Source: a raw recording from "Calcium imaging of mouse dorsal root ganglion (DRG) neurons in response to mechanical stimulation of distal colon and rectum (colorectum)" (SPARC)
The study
The authors keep mouse DRGs connected to the distal colon and rectum (colorectum) ex vivo in warm Krebs solution, apply mechanical and then chemical stimuli to the colorectum, and record neuron responses in whole ganglia from T12 to S1.

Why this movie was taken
It is one of many recordings made to characterise colorectal afferents and where they lie across ganglia; it was not chosen for what it shows. It films the L6 ganglion of a female mouse, 25.9 weeks, saline group. VGLUT2 sensory neurons express GCaMP6f (brighter when calcium rises). Only a small share of a ganglion's neurons serve the colon. The stimulus, read from the file name, is probably graded distension (steps from 15 to 60 mmHg); onset times are not recorded. Top panel: widefield fluorescence, reduced in size. Bottom panel: same field, aligned, each spot's rise over baseline relative to its surroundings (black none, white 7%), lightly smoothed; it hides field-wide changes, and focus shifts, movement or debris can light it up. Rings or crescents there when tissue shifts are probably dust. 175 frames, about 35 s (timed from this mouse's other recordings), one kept in 12, so brief events can be missed. Scale not recorded.

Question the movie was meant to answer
Do any neurons in this ganglion change their calcium signal during the recording, and if so which, when and for how long?

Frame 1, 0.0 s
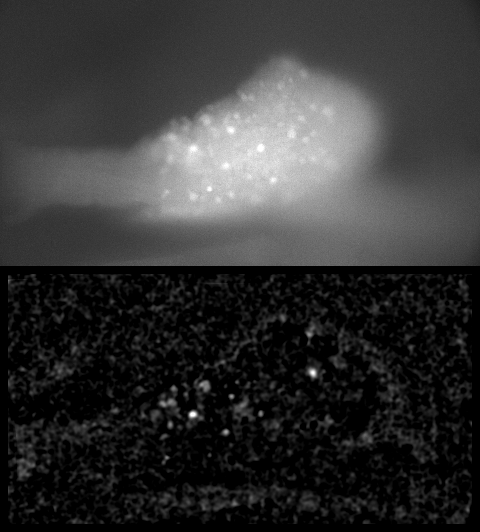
The L6 ganglion houses the cell bodies of pseudounipolar sensory neurons, each with one axon that splits into a branch to the periphery and one to the spinal cord. In mouse, L6 afferents reach the colorectum mainly through the pelvic nerve. Distension stretches their endings in the gut wall and triggers spikes. Spikes that invade the soma open voltage-gated calcium channels, and GCaMP6f brightens, with fast onset and a decay lasting around a second or more after a burst. The graded steps, probably 15 to 60 mmHg, should separate low- from high-threshold afferents, but only a few cells here are likely to serve the colon.

Dozens of VGLUT2 somata stand out above the diffuse glow of deeper cells and fibres, and an axon bundle leaves the tapered end. Resting brightness mixes GCaMP expression, depth and calcium, so a bright soma is not necessarily active. Two neurons are already clearly above their own baselines: a bright one near the axon bundle and a dimmer one toward the opposite, rounded end. Several neighbours of the first are weakly raised. The two may be firing spontaneously or recovering from earlier activity; the weak group could equally reflect focus or early bleaching. Without an onset time, none can be tied to distension yet.

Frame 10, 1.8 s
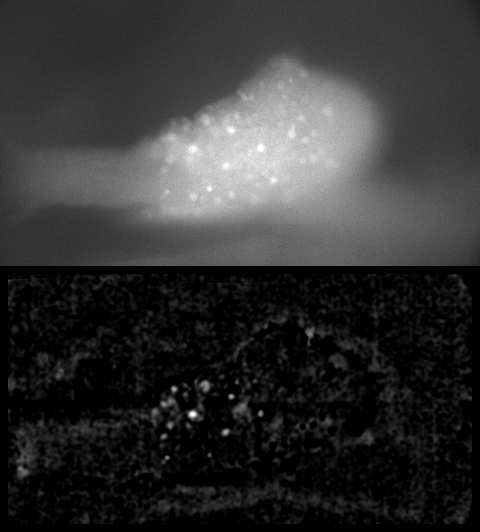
The dimmer neuron toward the rounded end has stopped firing and is clearing its calcium. Its GCaMP6f signal falls steadily from the start, is roughly halved by 0.8 s, is down to about a quarter by 1.6 s and levels off just above the background at 1.8 s, and its soma fades in the raw fluorescence too. No other cell fades like this, so a focus shift is unlikely. A smooth fall without rebound fits the tail of a brief burst that ended at or before the recording began. Pumps and exchangers probably remove the calcium while the indicator releases its own, and the two together set this decay. Because its rise was missed, the trigger remains unknown.

The bright neuron near the axon bundle does not follow this course: it and its weakly raised neighbours stay up almost unchanged. One burst should have decayed by now, so that neuron would need continued firing, or the whole group shares a position or focus offset. The neighbours' common steadiness favours the offset for them. No new neuron switches on.

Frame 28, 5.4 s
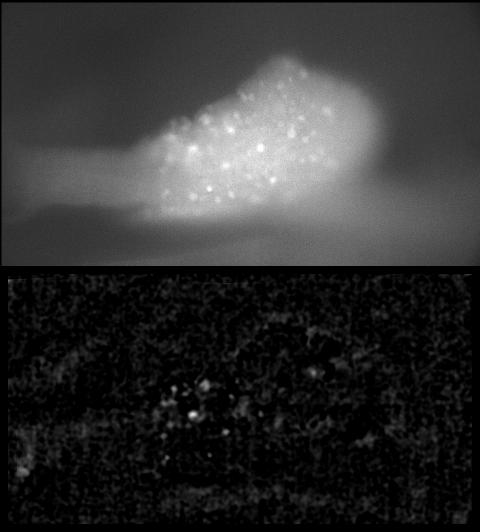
The ganglion stays quiet for about 3 s, then the neuron that was fading at the start fires again, weakly. A spot toward the rounded end is absent at 4.8 s, appears by 5.0 s and peaks near 5.2 s in exactly that neuron's place, while its soma gains about 4–5% in the raw fluorescence. In the same kind of preparation one spike raises somatic GCaMP6f by more than 3% (PMC6513768), so one or a few spikes would be enough. If so, the signal should now decay smoothly in place.

The ganglion starts to move just beforehand, at 4.6–4.8 s. Filling the colorectum could tug on the attached nerve and shift the ganglion, so this may be the first distension step and the spikes a response to it. Pressure is not recorded, however, and a neuron already active before the movement could have fired on its own.

The bright neuron near the axon bundle and its weakly raised neighbours, flat until about 4.4 s, dim together as the ganglion moves, as do faint signals along its edge. Independent neurons would be unlikely to fall in step, so a position or focus offset explains that group better than sustained firing.

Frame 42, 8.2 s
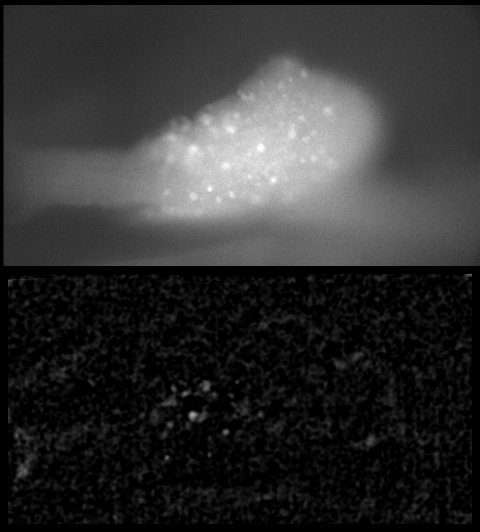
The neuron toward the rounded end clears the calcium from its small response, and no other neuron starts to fire. Its spot falls smoothly in place from 5.6 s and is back near its earlier level by about 6.4 s. Somatic GCaMP6f in this kind of preparation returns to baseline within 1–2 s of spiking (PMC6513768), so the course fits one or a few spikes. The decay runs on while the ganglion keeps creeping, so displacement is an unlikely source.

The ganglion drifts slowly in one direction throughout. If the gut is being held at a low distension pressure, a low-threshold afferent that kept firing should stay raised, and none does. The visible neurons may need more stretch or serve other targets.

The bright neuron near the axon bundle and its weakly raised neighbours dim slowly together as the creep proceeds, without fresh peaks. Faint patches along the bundle and outside the ganglion weaken as well, which spikes in individual somata would not explain. The changing position or focus therefore probably accounts for this signal, and the case for sustained firing in the bright neuron weakens.

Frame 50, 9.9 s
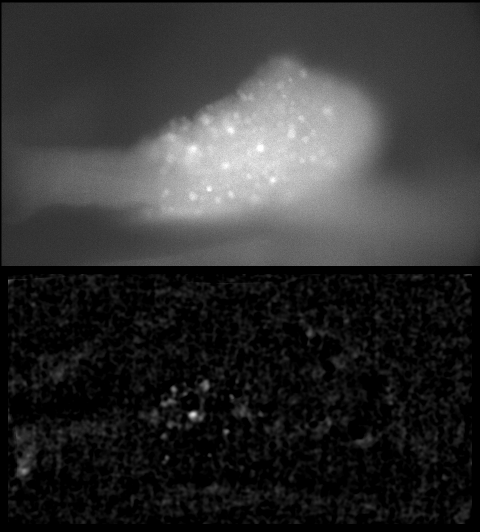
No neuron starts to fire before 9.9 s, but the ganglion moves back toward its starting position. The return comes at 9.7–9.9 s, about 5 s after the movement began. Distension in this kind of preparation is given as 5 s steps of 15, 30, 45 and 60 mmHg (PMC6513768), so the ganglion may have been pulled by a first, low step that has just been released. If so, only the neuron toward the rounded end fired during it, briefly, and no neuron held raised calcium through it.

The bright neuron near the axon bundle and its weakly raised neighbours change little or fade until about 9.3 s, then brighten together as the ganglion returns. Shared afferent drive could raise calcium in several somata at once. However, hazy patches on the bundle and outside the ganglion, where there are no somata, brighten at the same time, and the bright soma regains contrast in one step with the movement. A change of position or focus therefore explains the group best. A faint spot at the ganglion's upper edge appears with the return and is probably edge displacement.

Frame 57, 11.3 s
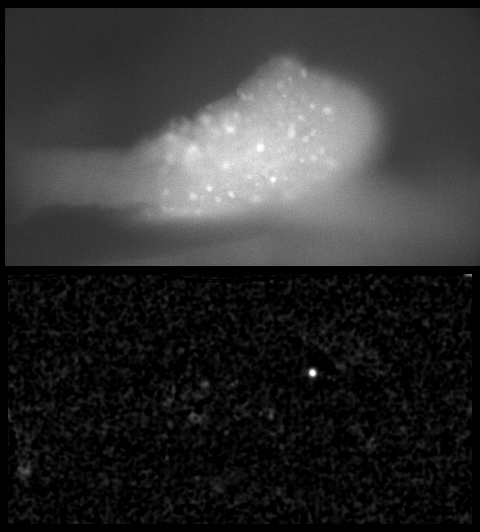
The neuron toward the rounded end that was fading at the start, and fired weakly near 5 s, now produces a large calcium response. It is faint at 10.1 s, climbs through 10.5 s and stays strong to 11.3 s, and its soma, barely distinguishable before, rises by about 14% in the raw fluorescence. A rise over about 0.6 s suggests several spikes whose calcium adds up faster than it is cleared. The contrast display saturates, but the raw soma is highest near 10.7 s and dips slightly by 11.3 s, so the first volley may already be ending. Its neighbours stay quiet, as expected if few cells share an input.

This rise begins after the ganglion has moved back and about a second before it moves out again at 11.1–11.3 s. Neither movement starts it, and if the movements mark distension, the pressure was probably down at its onset. Spontaneous firing or a gut contraction therefore fits better than a distension step.

By contrast, the bright neuron near the bundle, its neighbours and the cell-free hazy patches largely vanish with the new movement, which further supports position or focus, not sustained firing, for that group.

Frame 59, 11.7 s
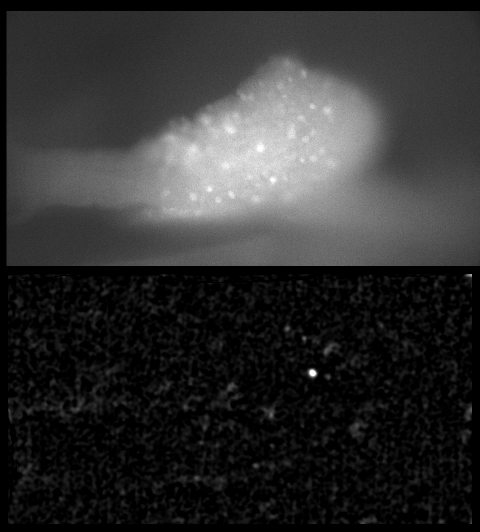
The first neuron takes on more calcium, with no sign of recovery more than a second after its rise began. Its GCaMP6f spot stays at full strength, where the contrast display saturates, but its raw soma climbs again, from about 14% to 18% above its surroundings between 11.3 and 11.7 s, after the slight dip that followed its first peak. Spikes have therefore probably been added, since one brief burst would now be decaying.

This second rise coincides with the ganglion moving further out. If that movement marks a new distension step, stretch may have added spikes to activity that was already under way. A continuing spontaneous burst, or a small contribution from displacement itself, would look similar.

No second neuron clearly joins it. Faint spots appear near the ganglion's upper edge, beside the responding cell and toward the lower side, while weak haze gathers on the cell-free axon bundle. These appear in step with the movement, so displacement or focus explains the scatter better than recruitment, although a weak response in one of these somata cannot be excluded.

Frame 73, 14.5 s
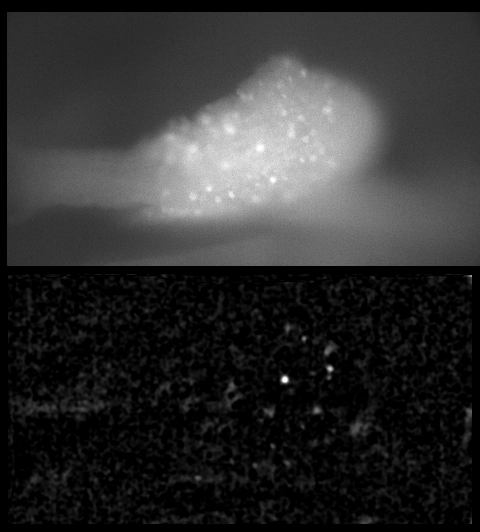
Three neurons begin to load with calcium while the first clears its own. The first starts to fall just after 11.9 s and, by 14.5 s, about 4 s after onset, is almost back to its earlier level. A decay over roughly two seconds fits calcium removal and indicator release after a spike train.

A second neuron nearby, on its axon-bundle side, is first visible at 11.9–12.1 s and climbs to display saturation by 14.1 s, its soma gaining about 11% in the raw fluorescence. So slow a rise suggests spikes accumulating over about two seconds. A third spot, on the rounded-end side of the first neuron, rises from about 12.1 s to roughly 6–7% above its starting level. It lies at the margin of a bright resting soma, but that soma's displacement signal jumped with the movement and then held, so a gradual rise is probably a real neuron. Below it, a fourth soma rises by 3–4% between about 13.5 and 14.5 s.

All three start within 1–2.5 s of the ganglion moving out, then climb while it is almost still, so displacement does not explain them. If the movement marks a second, higher distension step, they are probably distension-sensitive afferents that a first step did not recruit.

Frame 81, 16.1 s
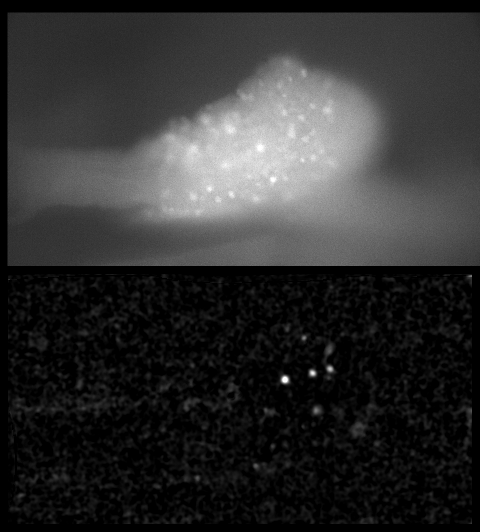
The first neuron fires again, less than a second after its calcium had nearly cleared, while the three others hold theirs. Its spot, in the same place as before, emerges by 15.3 s and is strong by 16.1 s. Its raw soma rises in two abrupt steps, at about 15.5 and 16.1 s, which suggests separate short volleys. Its onsets at about 5.0, 10.1 and 15.3 s are about 5 s apart. The ganglion barely moves here, so no new distension step need have set off this burst, and an intrinsic rhythm or gut-wall contractions remain possible.

The second neuron stays at display saturation, and its raw soma shows a true plateau 11–12% above its starting level. More than 2 s without decline favours continued spiking, as in a slowly adapting afferent under a maintained stretch. The third neuron holds 5–7% above its starting level even while the first was dark, so it does not simply mirror that cell. The fourth, below them, also stays raised at about 3–4%.

All four hold or rise at a steady ganglion position while haze on the axon bundle weakens, so a general focus change is an unlikely cause.

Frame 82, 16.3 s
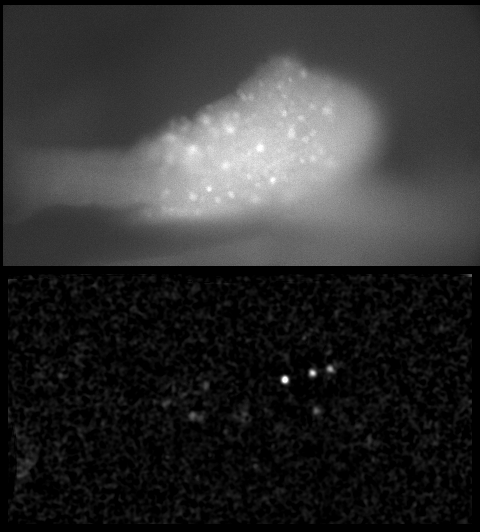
The active neurons stay loaded with calcium, and no further neuron convincingly joins them. Only about 0.2 s has passed, too short for pumps and exchangers to clear much calcium or for GCaMP6f to release it. The second neuron stays at display saturation and the first close to its recent level. The third, on the rounded-end side, is slightly dimmer, as is the fourth, weak one below them.

The ganglion jumps back toward its starting position during this step, about 5 s after it moved out. A 5 s step is the standard distension in this kind of preparation (PMC6513768), so a second step has probably just ended. If stretch was driving the second, third and fourth neurons, their calcium should now fall within a second or two. All the signals outlast the jump in place, which supports real calcium in these somata.

Faint patches near the axon bundle appear with the jump, while those at the upper edge and lower rounded end vanish. A crescent outside the ganglion, probably dust, appears too, so position or focus explains these changes better than new firing.

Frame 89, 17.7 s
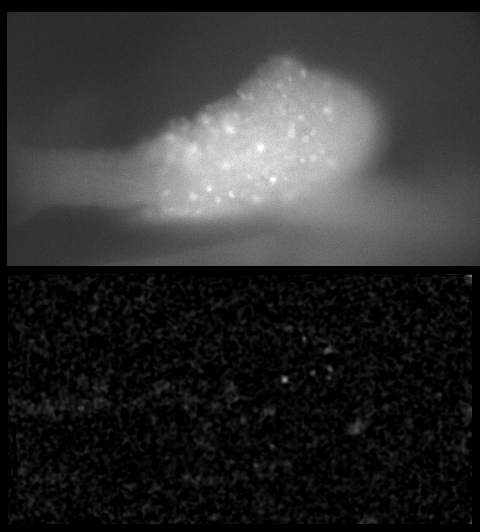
All four active neurons stop or sharply reduce their firing and clear their calcium together. The first fades from 16.3 s and is nearly in the background by 17.5 s, so its second large response lasted about 2 s. The second stays saturated in the contrast display until 16.9 s, but its raw soma is already falling from 16.5 s, from about 13% to 4% by 17.7 s, ending a response of roughly 5.5 s. The third falls close to background by 17.1–17.3 s, and the weak fourth loses most of its signal by 17.5 s.

The ganglion is almost still during these falls, and the patches near the axon bundle hold steady, so movement does not produce them. The decays begin at or just after the ganglion's return at 16.3 s. If that return marks release of the distended gut, the neurons have lost a shared stretch stimulus and their calcium is recovering at the usual rate of 1–2 s. The first neuron fits less well, because its bursts began out of step with the movements.

At 17.7 s the ganglion moves out again. The bundle patches and the crescent vanish with that shift, and the third neuron begins to recover, too early to say whether by displacement or calcium.

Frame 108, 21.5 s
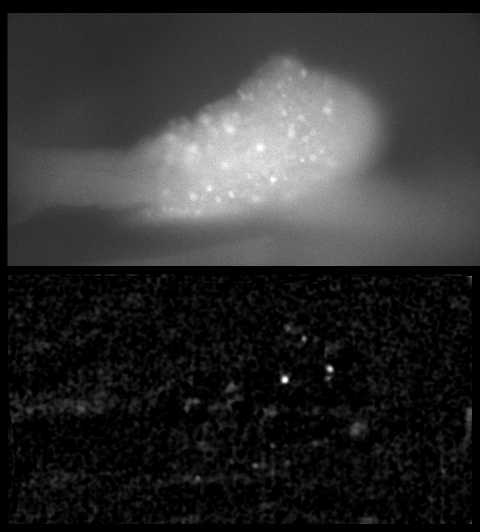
The second and third neurons load with calcium again together, soon after the ganglion moved out for the third time, while the first stays silent. The second, lowest at 17.9 s, rises from 18.1 s and peaks near 18.7 s, a quicker climb than in its first response. The contrast display stays saturated, but its raw soma then declines slowly, from about 13.5% to 10% by 21.5 s. Spikes probably continue at a falling rate, as in an afferent adapting to a held stretch. The third neuron climbs gradually to a maximum near 20 s and holds.

Two weaker cells join. A soma in the lower mid-ganglion rises by about 3% between roughly 18 and 19.9 s and clears by 21.1 s, and the fourth neuron, below the third, gains about 2% over the same period. The ganglion is nearly still throughout, so these slow changes are not displacement, although haze on the axon bundle and the third neuron's companion patches, which appeared with the move, are.

Renewed activity in the second and third within about half a second of the movement supports a shared drive, probably a third distension step. The first neuron does not follow, so its earlier bursts probably had another cause.

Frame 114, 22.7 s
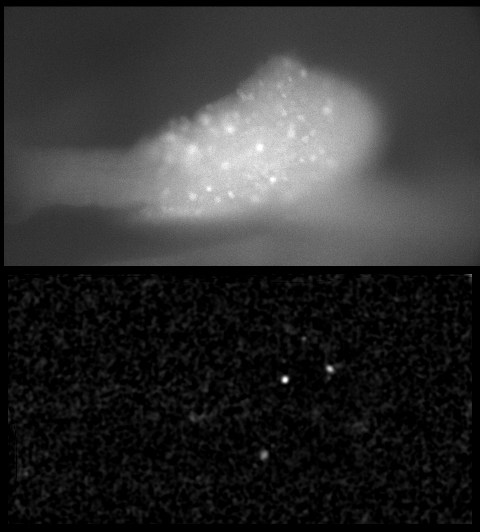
The lower mid-ganglion neuron starts a second weak calcium response. Nearly clear at 21.5 s, it is faint at 21.7 s, strengthens by 21.9–22.5 s and persists at 22.7 s, and its soma gains about 4–5% in the raw fluorescence. It sits where the weaker rise at about 18–21 s occurred, so one cell is probably firing a few spikes at a time. Repeated weak responses fit an afferent near its threshold, if the gut is being held under stretch. The rise precedes the ganglion's movement and outlasts it, which favours real calcium.

The second neuron stays at display saturation, almost 4 s into its second response, although its raw soma has slipped to about 9–10%, so spiking probably continues at a lower rate. The third holds with only slight dimming, and the first remains silent.

At 22.7 s the ganglion snaps back toward its starting position, again about 5 s after it moved out. The axon-bundle haze and most faint scattered patches vanish with it, confirming their source in position or focus. If this ends a third distension step, the second and third neurons should begin to lose calcium.

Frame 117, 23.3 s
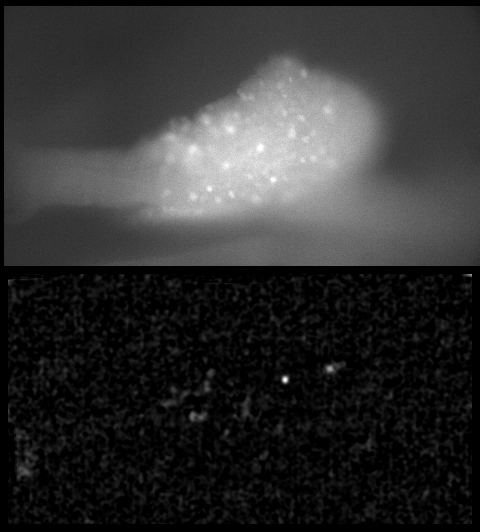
The lower mid-ganglion neuron stops firing and clears its small calcium load. Its spot weakens from 22.9 s, is faint at 23.1 s and almost in the background by 23.3 s, roughly 1.6 s after it was first seen. A rise over several tenths of a second followed by a fall through successive frames fits a few spikes, and so small a signal reaches the noise sooner than the first neuron's large one did. The ganglion had already moved back at 22.7 s and holds still through this fall, so the decay is probably calcium clearance and not displacement.

The second neuron stays near display saturation, more than 5 s into its second response, but its raw soma is just beginning to fall at 23.3 s. The first stays silent. The third dims only slightly, with a faint tail that suggests displacement contributes.

Several patches among the somata near the axon bundle appeared with the return and then hold, along with haze at the bundle's cell-free edge. Position or focus explains these better than recruitment. The neurons fall later and more gradually than the patches changed, as expected if they have lost a stretch stimulus.

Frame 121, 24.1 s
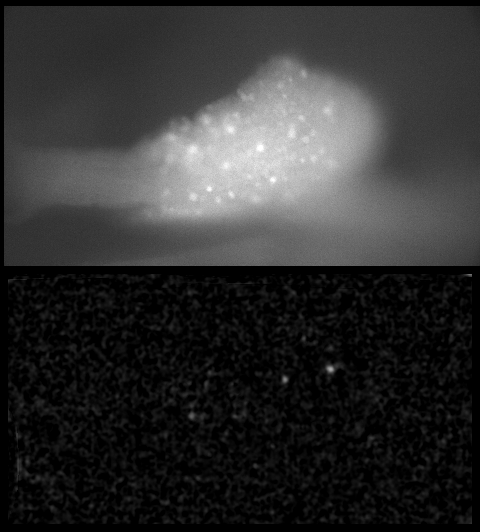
The second neuron stops or sharply reduces its firing and clears its calcium, ending a second response of about 6 s. Its GCaMP6f signal shrinks stepwise from 23.5 s and is weak but still visible at 24.1 s, while its soma sinks from about 7% to 4% above its starting level in the raw fluorescence. The ganglion is steady during most of this fall, so movement does not explain it.

Both of this neuron's full responses began within about a second of the ganglion moving out and ended within about 1.5 s of its return. That pairing points to an external drive, probably a distension step, more than to intrinsic bursting. Pressure itself is not recorded, so gut contractions that tug on the ganglion remain possible.

The first neuron stays silent. The third dips only modestly as its neighbour fades and becomes more compact at 24.1 s. This favours a real calcium signal with some displacement added, although it recovers less than the second neuron, so slow clearance or continued firing is likely there.

The patches near the axon bundle stay steady until 23.9 s, then fade together with the cell-free haze as another movement is about to begin, confirming position or focus as their main source.

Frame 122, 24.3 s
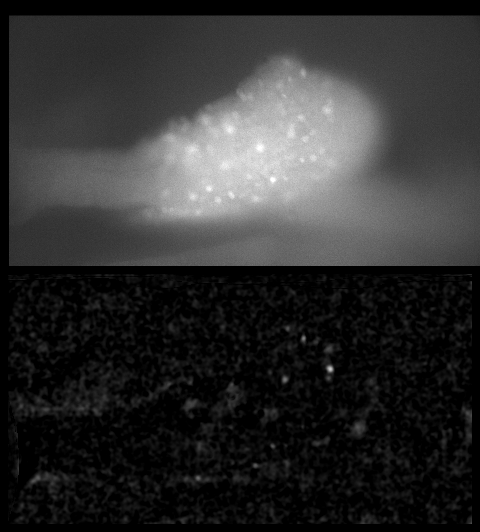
No neuron convincingly starts to fire in this 0.2 s step. The second neuron is still clearing its calcium, and its weak GCaMP6f spot is slightly dimmer. So short an interval allows little removal by pumps and exchangers, so this fits the tail of its second response, with no sign yet of a third burst. The first neuron stays silent.

The ganglion jumps outward for the fourth time and further than before, and small somata smear in the raw fluorescence. Successive jumps have come about 6.5 s apart, each held for about 5 s, which is what a series of rising 5 s distension steps pulling on the attached ganglion would produce, though no pressure trace confirms it. If so, this is the highest step.

Haze returns at once along the cell-free axon bundle and the ganglion's lower margin, with faint spots near the upper edge and among the somata. Firing in separate neurons would not light up regions without cell bodies, so displacement or focus explains these better than immediate recruitment. The third neuron keeps its signal but regains a small companion spot, which comes and goes with position.

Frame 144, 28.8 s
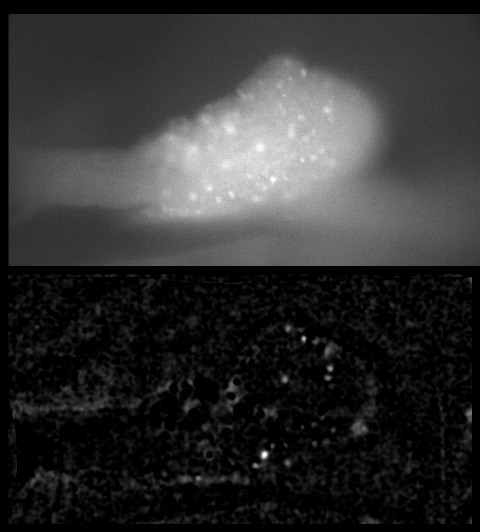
The lower mid-ganglion neuron becomes strongly active, while the second neuron responds a third time but more weakly. Both start at about 24.5–24.7 s, within half a second of the ganglion's fourth and largest outward jump. The lower neuron reaches about 7% above its surroundings by 25.1 s and 10% by 27–28.8 s. It is in the same place as the two earlier weak responses, so one cell that barely fired after the third jump now fires strongly, as expected of an afferent recruited by rising pressure. Prior firing could also have sensitised it.

The second neuron peaks at about 8%, below its earlier 12–13%, falls from about 26 s and is weak by 27.4 s, with only a small rebound near 28 s. It declines while the ganglion is still held out, which suggests adaptation to the maintained stretch. The third neuron rises to a maximum near 25 s, dips and partly recovers. The fourth and the first add no clear response.

Dark holes over bright resting somata and persistent bundle haze appeared with the jump, so they reflect position or focus, not inhibition. The slow rises and falls of the neurons at a nearly fixed position do not.

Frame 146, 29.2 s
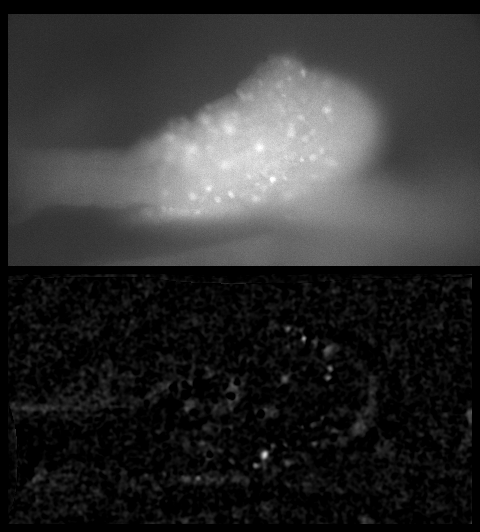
The lower mid-ganglion neuron begins to lose calcium, and no other neuron convincingly starts to fire. Its GCaMP6f spot is still the strongest signal in the ganglion, but it leaves display saturation at 29.0 s and its raw soma falls from about 10% to 7%. Its spiking has therefore probably slowed or stopped after about 4.5 s, so adaptation is possible, as is the end of the stretch that drove it. The second neuron's small residual signal weakens a little more, which fits calcium clearance. The first neuron stays silent.

The ganglion is still held out at 29.2 s. The haze on the cell-free axon bundle and along the lower margin starts to weaken, and several dark holes over resting somata shrink, perhaps because the display's smoothing in time blends in a movement about to come. Such quick partial recovery points to position or focus, since bleaching could not reverse. The third neuron also dims along with the weak patches near the upper edge, so some of its fall may be displacement.

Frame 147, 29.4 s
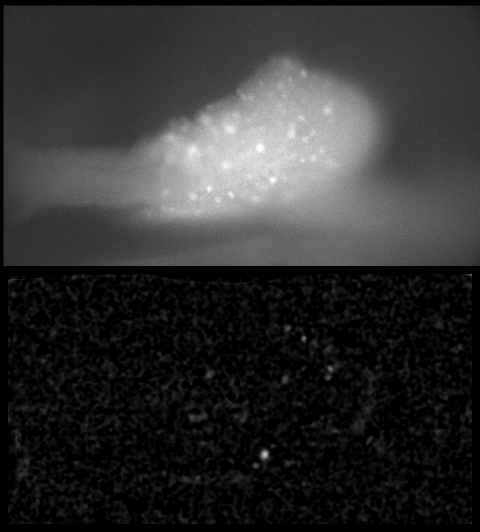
The lower mid-ganglion neuron continues to clear its calcium, and no other neuron convincingly starts to fire. Its GCaMP6f spot is still the strongest signal, but its raw soma is now about 6% above its surroundings, down from 10% half a second earlier. A fall through three successive frames fits pumps and indicator release outpacing any remaining calcium entry.

The ganglion snaps back, again about 5 s after it moved out. If this marks release of a fourth distension step, the lower neuron's strong response occupied nearly the whole step and is ending with it.

The haze on the cell-free axon bundle and lower margin almost disappears, while most dark holes over resting somata fill in. This completes the recovery begun at 29.2 s and confirms that those holes reflected position or focus, not inhibited neurons or bleaching. The lower neuron's signal survives the reset in place, so displacement is an unlikely source.

The third neuron and the upper-edge spots persist but dim, so displacement had added to them without necessarily creating them. A faint patch near a resting soma toward the bundle appears with the shift, making recruitment unlikely.

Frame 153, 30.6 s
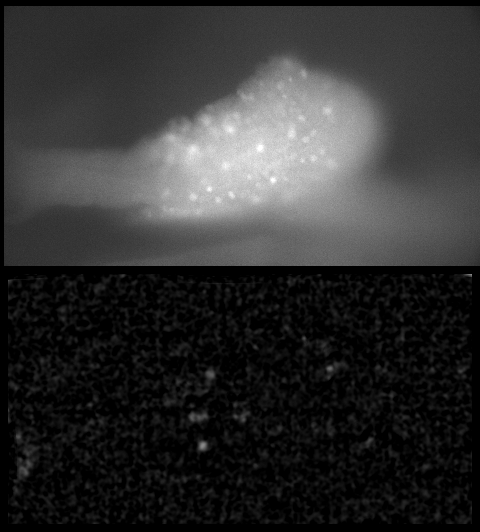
The lower mid-ganglion neuron finishes clearing its calcium, and a possible new neuron, on its axon-bundle side, starts to respond. The first of these is already well down by 29.6 s, falls through successive frames and is nearly lost in the background by 30.6 s. The decay has taken about 1.6 s since 29.0 s, as expected after a spike train, and ends a response of roughly 6 s.

The new spot is faint at 30.0 s and climbs to 30.6 s, while a soma in that place gains about 4% in the raw fluorescence. That is enough for one or a few spikes. Several patches among somata near the bundle, and haze at the bundle's cell-free far end, came with the movement at 29.4 s and then hold, so displacement explains those better than this later, local rise. Because it begins after the ganglion has returned, it is not a response to a held stretch. It could be a response to release or spontaneous firing.

The third neuron also brightens briefly at about 30.2 s and fades again at a steady position, consistent with a little late spiking.

